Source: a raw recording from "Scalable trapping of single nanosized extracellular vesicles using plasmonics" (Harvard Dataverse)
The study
The authors manipulate nanosized extracellular vesicles (EVs) in liquid on a gold nanohole chip, using geometry-induced electrohydrodynamic tweezers: an a.c. electric field, in some movies with a 973 nm laser, and fluorescence imaging on an sCMOS camera. The work is cell-free.

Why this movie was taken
It views many traps at once, an array of about 5 x 4, with the a.c. field on (per the paper). The field is meant to drive fluid flow toward trap centres. No switching times are recorded, and no laser position is marked. The sample is commercial FITC-labelled EVs (CD63+ exosomes, 30-150 nm; source cells unknown). Grey is fluorescence: an EV appears as an unresolved bright spot, so its size and shape cannot be read. Dark discs and their surrounds are the chip's traps; fixed specks may be debris. EVs are passive, moving only by diffusion and applied forces. There are 47 frames, 15.3 s of source playback at 3 distinct frames/s; real frame interval and pixel size are unknown. The frames come from compressed video, with repeated frames removed, borders cropped, slight blur and one fixed contrast, so faint spots may be lost in noise.

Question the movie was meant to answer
With the a.c. field on, where are EVs found relative to the traps, how many are at each, and do their positions change over time?

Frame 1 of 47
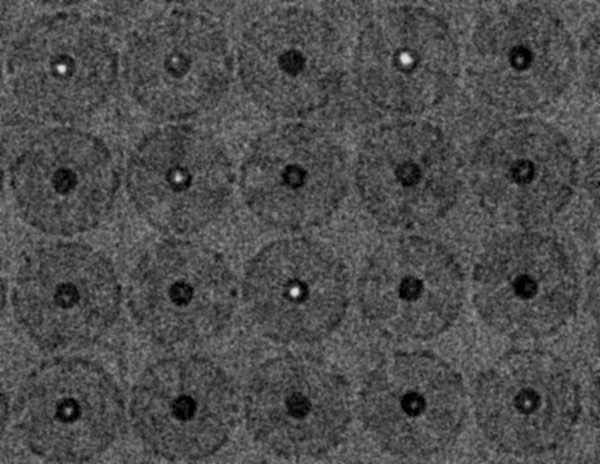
The actors here are extracellular vesicles, membrane-bound packets that cells release. CD63, the tetraspanin on this FITC-labelled preparation, is typical of exosomes formed inside multivesicular endosomes. Free of their source cells, the vesicles have no motor: at 30-150 nm they should diffuse several micrometres in a second, so one that stays put must be held by something. According to the paper, the a.c. field drives fluid inward over the patterned gold, carrying vesicles to each trap centre, where opposing flows meet and stall; short-range attraction to the surface probably helps hold them there. The movie tests whether vesicles gather at these sites, how many each site holds, and whether they stay.

Already at the start, vesicles appear to occupy some centres. Four of the twenty full traps have a clear bright spot within the dark disc: the first and fourth of the top row, the second of the next and the third of the one below. Several others have a fainter central glow, perhaps a dimmer or out-of-focus vesicle, or just the chip's own optics. The remaining centres look empty, and no vesicle stands out between traps, though faint ones could be lost in noise. Each spot could be one vesicle or several, and a single frame cannot separate trapping from sticking.

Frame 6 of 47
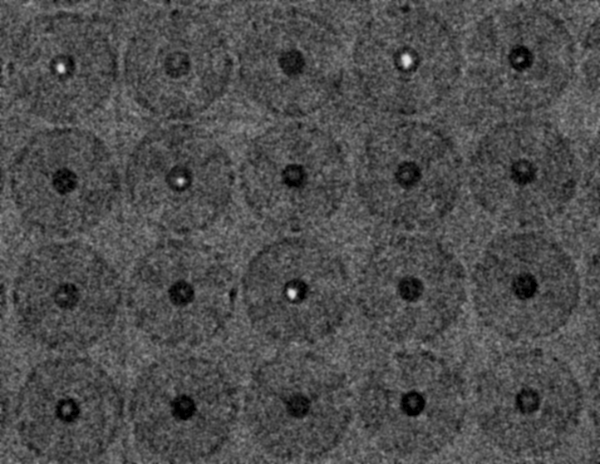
The same four traps keep their bright vesicles throughout, and none visibly escapes or arrives. Free vesicles this small should wander far, so their persistence means something is holding them, though not rigidly. The vesicle in the second row's second trap sits slightly lower within its dark disc than before, and the one in the third row's third trap has shifted slightly to the side. Both made small back-and-forth excursions while the discs stayed put, so chip drift does not explain them.

Such jitter suits Brownian motion inside a shallow trap, with inward flow probably returning each vesicle whenever thermal kicks push it away. The excursions are several times larger than noise would give a fixed spot, which argues against firm sticking; a loose surface tether remains possible.

Some of the fainter central signals move too. The small spot in the first bottom-row trap shifts from frame to frame far more than a stationary glow should, and the one in the fifth top-row trap wanders to the side of its disc. Both are therefore probably dim vesicles already held there, so four is the count of bright vesicles, not of all vesicles. None of the spots can reveal whether it is one vesicle or several.

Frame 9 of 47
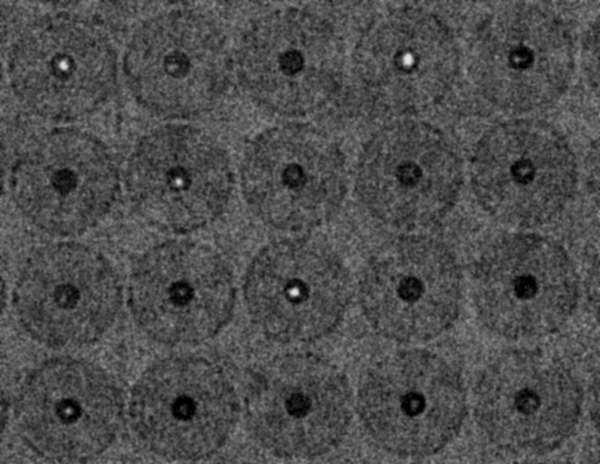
The four bright vesicles are still confined, each shifting within its own trap, and none escapes or is joined by a visible newcomer. The first vesicle in the top row passes the middle of its dark disc, from below on one side to above on the other, while the one in the third row moves from off-centre back toward the middle. The second-row vesicle rises and then drops back. Because the steps differ in direction from trap to trap, a shared pulse of flow or chip drift is an unlikely cause. Independent thermal kicks, opposed by a restoring pull within each trap, fit better, though loosely tethered vesicles could look similar.

No bright vesicle crosses the space between traps, so the supply of free vesicles near the surface is probably sparse, or they pass too fast or too dimly to register. The fourth top-row vesicle remains the brightest, without a stepwise drop that would suggest loss from a cluster, although its core is clipped by the display; its brightness could reflect dye load, focus or number. The dim spots in the first bottom-row and fifth top-row traps also keep shifting within their discs, as weakly labelled or smaller vesicles would, and neither leaves.

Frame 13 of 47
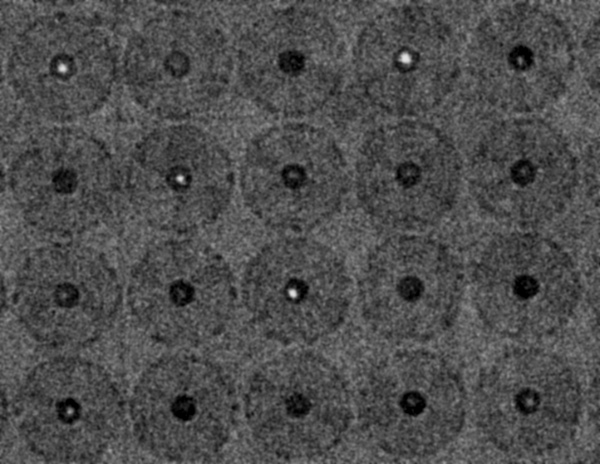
The four bright vesicles keep exploring their traps without leaving, so confinement persists and occupancy is unchanged. The third-row vesicle shows this best: it shifts to one side of its dark disc, then lower, then across to the other side, while the disc stays fixed. The second-row vesicle also crosses the middle of its disc and comes back. Such wandering suits thermal motion in a soft trap, where inward flow could balance the kicks; the third-row vesicle's curved path is too short to show circulation. A flexible tether could still allow steps this small, and because the real frame interval is unknown, they cannot be turned into a trap stiffness.

The third-row vesicle is also losing light. Its total fluorescence is now about a fifth below its starting level, while the other three keep theirs, so a change in illumination or focus across the chip is unlikely. Bleaching of its FITC, or gradual loss of members from a cluster, could explain it.

The compact spot in the first bottom-row trap moves about its centre as much as the brighter vesicles do, so it is better read as a dim held vesicle than as chip optics. No vesicle visibly approaches an empty trap.

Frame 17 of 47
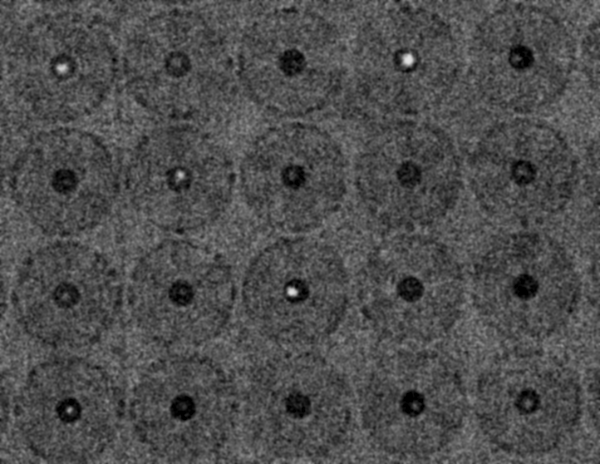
The trapped vesicles remain confined, and the brightest one now shows mobility too: the fourth top-row vesicle shifts from one side of the middle of its dark disc to the other, while the disc stays put. It keeps its brightness, so nothing suggests a vesicle leaving a cluster. This makes rigid attachment less likely for this site as well, though a flexible tether could permit such a small shift.

The second-row vesicle drops lower, then returns upward and looks dimmer, but its total light is unchanged. Its light has been spread, by motion during the exposure or a brief move out of focus, so the dimmer look is not evidence of loss. The third-row vesicle stays mostly on one side of its disc, perhaps because its trap's balance point is off-centre or a weak surface contact biases it; this stretch is too short to decide.

The dim spot in the first bottom-row trap makes one of the largest moves of the interval, stepping to one side of its disc and back. Chip optics or a stuck vesicle would stay put, so this trap probably holds a dim, mobile vesicle. Occupancy is otherwise unchanged.

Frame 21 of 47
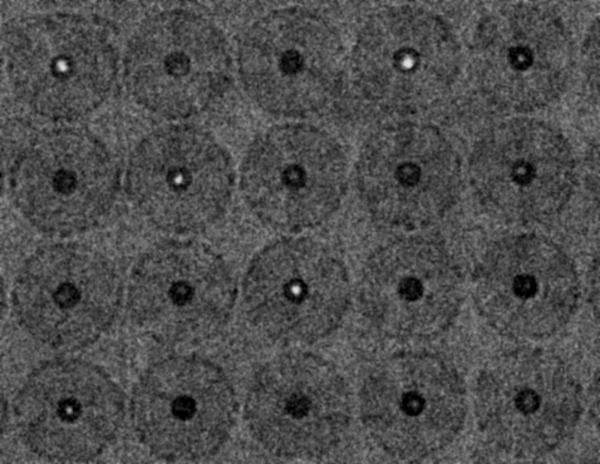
The four bright vesicles stay trapped, and two uncertainties from the last interval ease. The second-row vesicle, dim and blurred at first, becomes compact and bright again near the middle of its disc. While it was blurred its total light did not fall, so it was spread by motion during exposure or a brief change of height, and neither lost nor lastingly bleached.

The third-row vesicle drifts from the side of its trap back to the centre. Nothing is therefore fixing it at the side, although the balance point it wanders around could still lie off-centre; a thermal excursion followed by return is simplest, and a flexible tether is still not excluded. The first top-row vesicle meanwhile moves sideways, then lower and back toward the middle, out of step with the others, again arguing against a shared flow pulse.

The dim spot in the fifth top-row trap spreads and drops low in its disc, then is compact again near the middle. It was there before, so this is a dim vesicle moving within its trap and not a new capture.

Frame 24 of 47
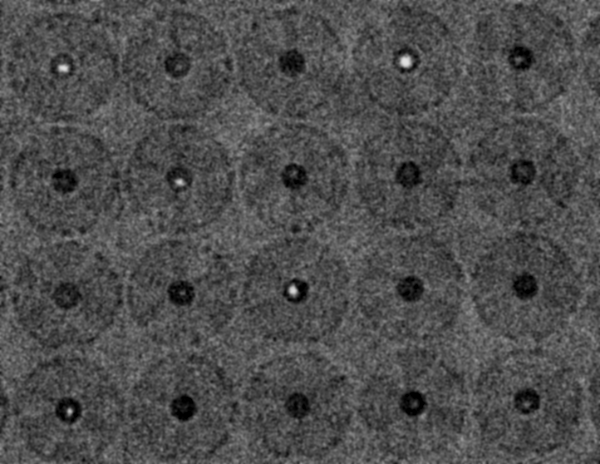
The four bright vesicles remain held but mobile, and none leaves or gains a visible partner. The third-row vesicle stays just above the middle of its dark disc and then steps to one side, so its earlier return to centre was not a final settling. Repeated departures and returns fit thermal wandering against a soft restoring flow, although a slack tether could still limit it in the same way. Its light has meanwhile slipped to roughly three-quarters of the starting level, so its fading continues.

The second-row vesicle dims into a short streak, then becomes compact again lower in its disc. Movement during the exposure would explain both the streak and the new position, and makes that a likelier cause of its earlier dimming too, though noise or two close vesicles could look similar. The first top-row vesicle also sinks within its trap, and the fourth swings back and forth about as far as the others.

The dim fifth top-row spot shifts to the side of its disc and weakens, as a faint vesicle moving in its own trap would. Empty traps still gain no clear vesicle.

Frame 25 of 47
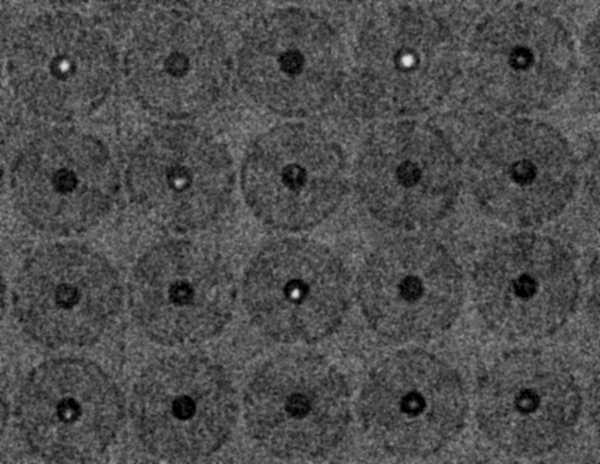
The four bright vesicles remain trapped, and over this single frame step the one in the third row makes the clearest move, leaving the side of its dark disc for a point just below the middle while the disc stays still. Its sideways displacement was therefore brief again, as expected if thermal kicks push the vesicle off-centre and inward flow draws it back. It has not returned exactly to the centre, though, and a slack tether would allow the same step.

The first and fourth top-row vesicles shift slightly upward, whereas the second-row vesicle stays low in its disc. These unequal moves again suggest that each vesicle is jostled independently. The second-row vesicle shows a single spot, so the streak seen earlier has not developed into two separable vesicles. The dim vesicle in the first bottom-row trap drops well below the middle of its disc, a step almost as large as the third-row one, and no vesicle visibly arrives or leaves.

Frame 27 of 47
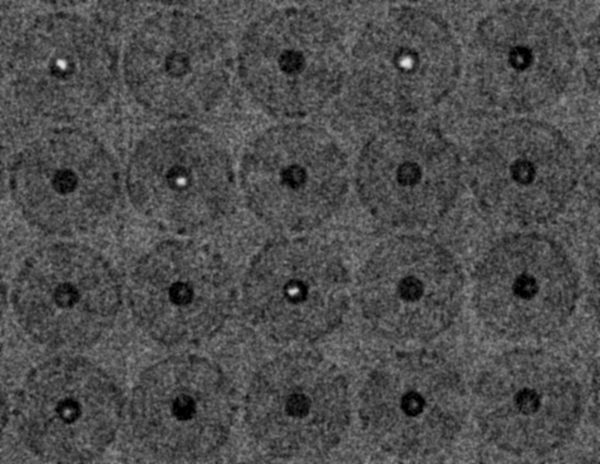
The four vesicles stay held while still wandering within their traps, so the balance between thermal kicks and whatever confines them has not visibly changed. The third-row vesicle moves from just below the middle of its dark disc to the lower side, then rises and appears as a short sideways streak. The second-row vesicle streaked briefly before and then became compact again, so a similar streak at another site is better explained by movement during exposure than by a pair of vesicles at each, although noise or two close vesicles remain possible.

The second-row vesicle crosses the lower part of its disc from one side to the other and brightens as it becomes compact, again showing that its dim spells reverse. The first top-row vesicle moves toward the upper edge of its disc, whereas the fourth barely shifts. These mismatched moves still favour independent jostling, with a slack tether not excluded. No vesicle escapes or visibly arrives.

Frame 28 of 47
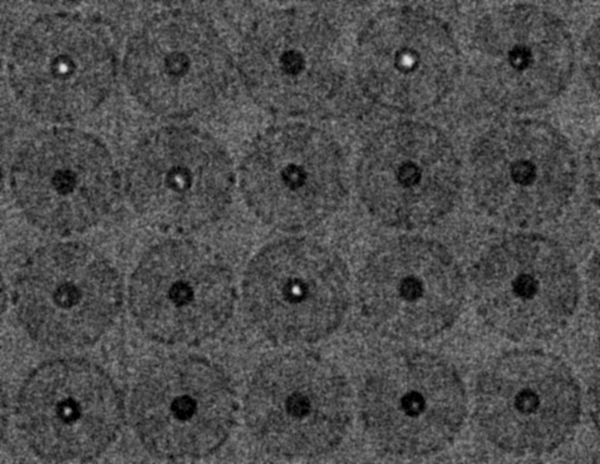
The four bright vesicles stay trapped, and the third-row one helps settle what its streak meant: in the next frame it is a single compact spot, back near the middle of its dark disc. One vesicle moving during the exposure explains this more simply than two lying side by side, although a pair too close to resolve would look the same. The second-row vesicle does the reverse, going from a compact spot low in its disc to a slanted streak nearer the middle. The streak looks dim but carries the same total light, so the vesicle has moved during the exposure and has not been lost.

The first top-row vesicle drops from above the middle of its disc to just below, while the fourth rises slightly. These opposite moves again fit independent thermal kicks within each trap, with inward flow or a slack tether limiting them. None of the vesicles goes near its disc's rim: even these excursions stay within the inner third. No vesicle visibly arrives or escapes.

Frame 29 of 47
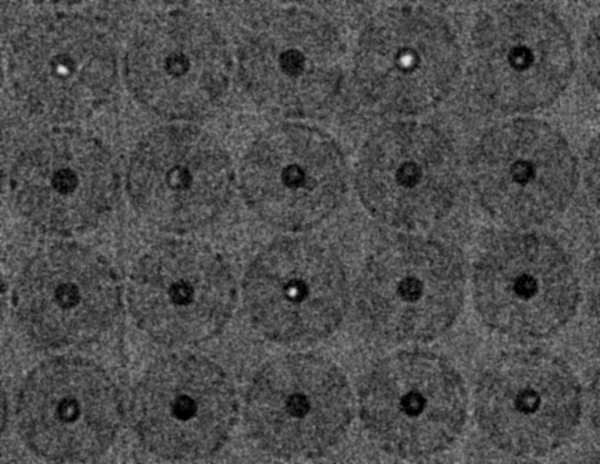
Three bright vesicles remain clearly trapped, while the second-row one has lost its outline. Its streak has given way to a faint, diffuse patch toward one side of its dark disc, with no compact spot left. Its light is mostly still there: summed over the whole disc it is only about a tenth below usual, and the shortfall is mainly in the middle. The vesicle has therefore probably swept around that side of its disc during the exposure, or risen out of focus, and is more off-centre than any held vesicle so far. Bleaching is unlikely, because it would remove light and not spread it. Escape may have begun, although no bright vesicle appears outside the disc.

The third-row vesicle stays compact as it moves from near the middle to the side of its disc, further supporting one mobile vesicle over a pair. The first top-row vesicle sinks well below the middle of its disc, and the fourth barely moves, so the traps still behave independently. No empty trap gains a clear vesicle.

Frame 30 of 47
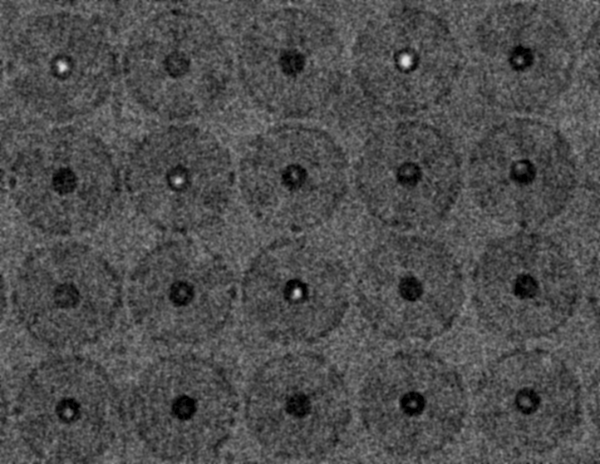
The second-row vesicle is back as a compact bright spot near the middle of its dark disc, so all four bright vesicles are again clearly held. Its total light is at its usual level, which confirms that the diffuse patch was spread light and not bleaching, and that it did not escape. Fast movement during exposure, or a brief rise out of focus followed by a return, is the simplest cause. Inward flow could have drawn it back, though a slack tether could do the same. A different vesicle replacing the first within one frame cannot be excluded, but none is seen leaving or arriving.

The third-row vesicle crosses from one side of the middle of its disc to the other, remaining a single spot, while the first top-row vesicle rises from below toward its centre. The fourth barely moves. These unequal returns still fit separate thermal excursions within each trap. The dim first bottom-row vesicle shifts too, and occupancy is unchanged.

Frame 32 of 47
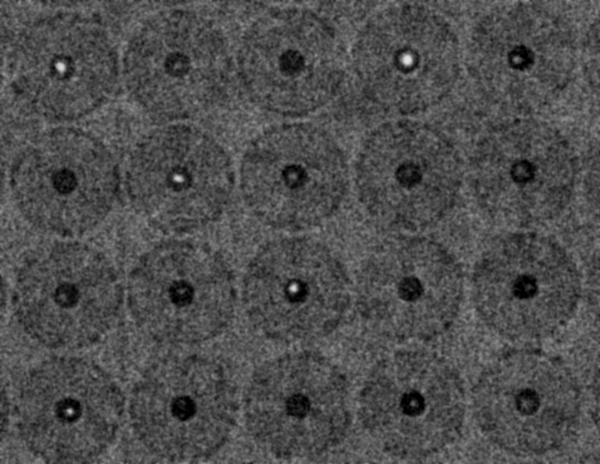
The four bright vesicles remain held, and the second-row one strengthens the case that its diffuse frame was only a brief excursion. It stays bright near the middle of its dark disc through the interval, ending slightly higher and stretched sideways, probably by motion during the exposure.

The third-row vesicle wanders most: from just below the middle it moves to the lower side of its disc, then up along that side, while staying a single compact spot. The path curves, but three positions cannot separate a slow swirl from random thermal steps. Its total light has now fallen by more than a third since the start, with no single large drop. The first and fourth top-row vesicles shift little, so a shared flow pulse is again unlikely. Soft confinement by inward flow fits, with a slack tether still possible.

The first bottom-row spot sharpens as it crosses the middle of its disc. A point that brightens, weakens and moves in this way behaves like the bright vesicles, only dimmer, so it is a vesicle already held and not a new capture.

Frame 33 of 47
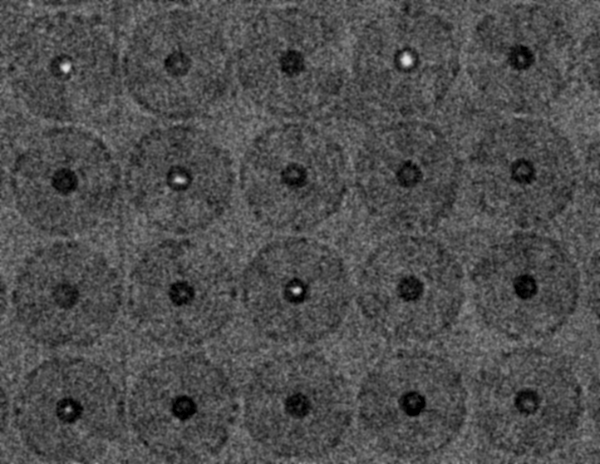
The four bright vesicles stay confined while continuing to move independently. The first top-row vesicle makes the clearest step, crossing from one side of the middle of its dark disc to the other without dimming. The third-row vesicle returns from the side of its disc to near the centre, so its curved path has not continued as a swirl. That favours random thermal excursions checked by a restoring pull, probably the inward flow, although a slack tether could act similarly. The fourth top-row vesicle barely moves.

The second-row vesicle stays near the middle but is now stretched sideways for a second frame running. Movement during the exposure still explains this, but the repeated direction keeps two unresolved vesicles possible; two frames cannot decide.

The dim vesicles move as well: the one in the fifth top-row trap shifts from the side of its disc to the middle and blurs, and the first bottom-row one crosses its centre. Neither leaves, so occupancy is unchanged.

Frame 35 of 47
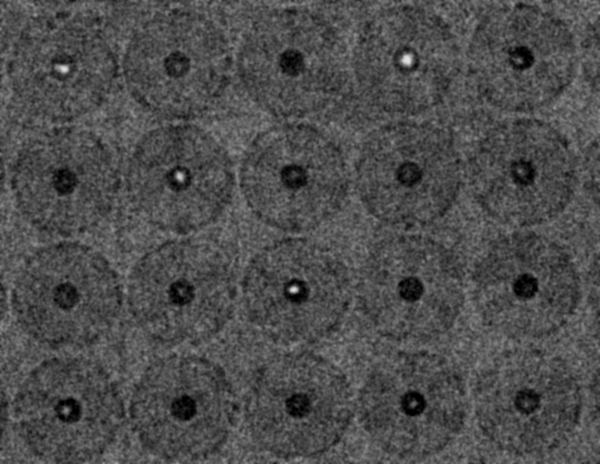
The four bright vesicles remain trapped, and the second-row one answers the question left by its repeated sideways stretch. It becomes a compact spot low in its dark disc, then a compact spot just above the middle. One vesicle moving during the exposure therefore explains the stretch better than a stable side-by-side pair, although two vesicles too close to resolve would look the same.

The first top-row vesicle crosses back to the other side of its disc's middle, then is itself drawn out sideways just below it. Brief streaks have now appeared at three of the four bright sites, as expected if each vesicle sometimes moves appreciably within one exposure. The third-row vesicle dips below centre and then shifts to the side, while the fourth top-row one barely moves. Separate thermal kicks within soft confinement still fit, with a slack tether possible.

The dim first bottom-row vesicle is sharp near its centre and then weaker to one side, moving as the bright ones do. No vesicle visibly arrives or leaves.

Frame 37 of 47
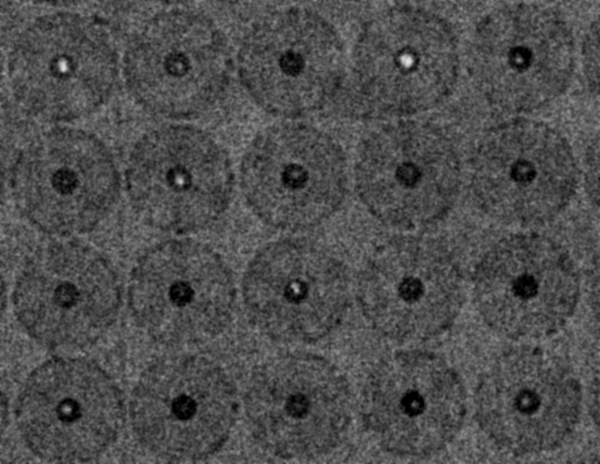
The four bright vesicles remain trapped, and the changing direction of their streaks further supports motion during the exposure over a fixed side-by-side pair. The first top-row vesicle, drawn out sideways before, becomes more compact and then stretches vertically as it rises to the middle of its dark disc; two vesicles tumbling together could still look similar.

The third-row vesicle moves from the side of its disc to below the middle, then becomes a slanted streak above it. The second-row vesicle spreads into a diffuse patch near the middle, then returns as a compact spot lower down. Both look dimmer when spread, yet neither loses total light in those frames, so fast motion or a brief change of height is enough. Spreading of this kind is therefore not peculiar to the second-row vesicle.

The fourth top-row vesicle barely moves here, so its confinement may be tighter or its surface contact stronger. The dim first bottom-row vesicle swings from one side of its centre to the other and back, and occupancy is unchanged.

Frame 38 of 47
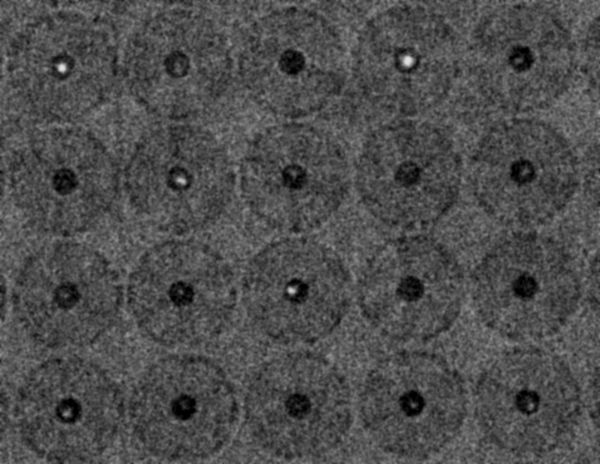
The four bright vesicles stay trapped, and the third-row one recovers from its streak within a single frame, becoming a compact spot at the side of its dark disc. The streak was therefore spread light, with no sudden loss. Beneath these frame-to-frame changes, however, this vesicle really is fading: its total light is now about two-fifths below the starting level, probably through FITC bleaching or gradual loss from a cluster. The first top-row vesicle likewise contracts from a vertical streak to a compact spot slightly lower in its disc.

The second-row vesicle does the opposite, going from compact to stretched sideways with a slight slant, just below the middle. This fits movement during the exposure, but the streak is bright and slightly uneven along its length, so two vesicles that only sometimes resolve remain possible at this site. The fourth top-row vesicle barely moves.

One vesicle stretching while two others sharpen again suggests independent thermal motion, with inward flow or a slack tether limiting it. The dim first bottom-row vesicle drops well below its centre in the same step, and no vesicle visibly arrives or leaves.

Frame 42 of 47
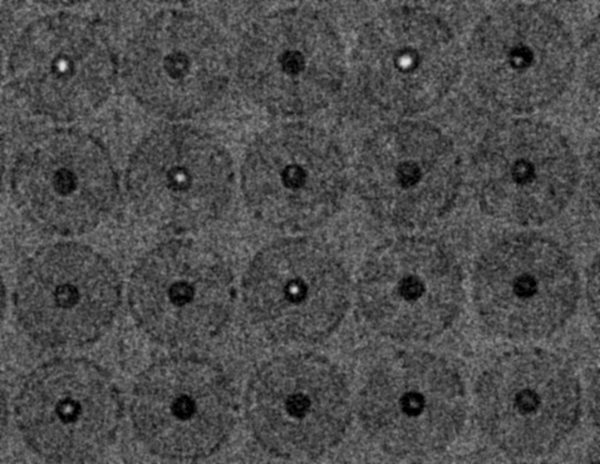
The four bright vesicles stay confined, and the second-row one again argues against a fixed side-by-side pair. Its bright, slanted streak shrinks to a more compact spot that stays low in its dark disc for a few frames, then rises to the middle. One vesicle moving during the exposure explains this more simply than two that come and go from view, although an unresolved pair is still possible.

The third-row vesicle moves from the side of its disc toward the middle, goes back to the side and returns again. Such repeated reversals suit thermal kicks against a restoring pull, probably the inward flow, rather than steady circulation; a slack tether could also produce them. The first top-row vesicle swings from one side of its centre to the other and then rises to the middle. The fourth is no quieter than the rest here: it jumps upward, comes back and then crosses to the other side, keeping its brightness while the third-row vesicle goes on fading.

The dim first bottom-row and fifth top-row vesicles stay in their traps, the first wandering as widely as the bright ones. No vesicle visibly arrives or escapes, so occupancy is unchanged.

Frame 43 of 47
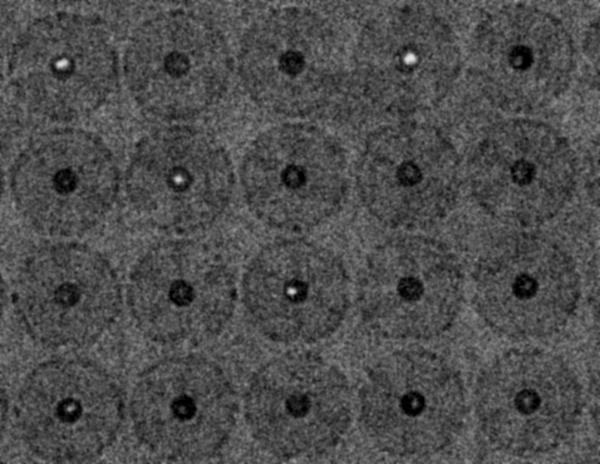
The four bright vesicles stay trapped, and the fourth top-row one, on the whole the least mobile, now makes the clearest move. In one frame step it crosses from one side of its trap's centre to above it on the other side, while the disc stays put and the vesicle stays bright and compact. It ends about a third of the way out to the disc's rim. This weakens my earlier suggestion of tighter confinement or stronger surface contact there, although a slack tether would allow this too.

The third-row vesicle moves the opposite way, from near the middle to the side of its disc, and the second-row vesicle shifts only slightly. Such opposed steps fit separate thermal kicks, not a shared flow pulse. The first top-row vesicle stretches sideways, probably by moving during the exposure.

The dim first bottom-row vesicle also crosses its centre, while the fifth top-row one weakens and blurs but is not seen to leave. No vesicle visibly arrives.

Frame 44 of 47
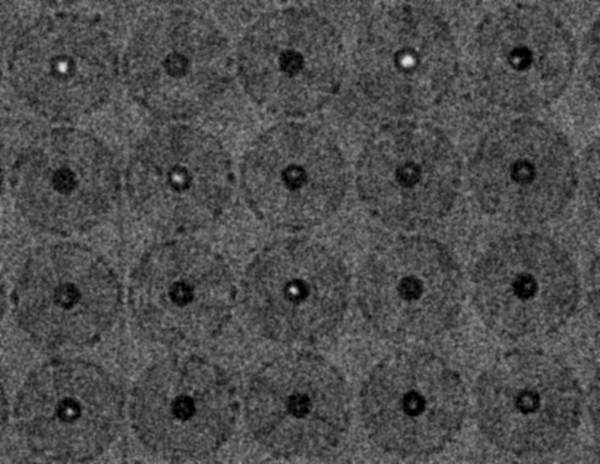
The four bright vesicles stay trapped, and the fourth top-row one shows that its large excursion was brief: within one frame it returns from above and to one side of its centre to near the middle, still bright and compact. No surface contact held it at the far point.

The first top-row vesicle contracts from a sideways streak to a compact spot slightly lower, near its own centre, and the third-row vesicle moves partway back from the side of its disc. These returns run in different directions, each toward its own trap centre, as expected if inward flow restores each vesicle separately. Any confined particle tends to drift back after an excursion, however, so a slack tether would look the same. The second-row vesicle shifts only slightly upward and off-centre.

The dim fifth top-row vesicle becomes compact again at the side of its disc, which shows it had not left, and the first bottom-row one drops below its centre. No vesicle visibly arrives or escapes, so occupancy is unchanged.

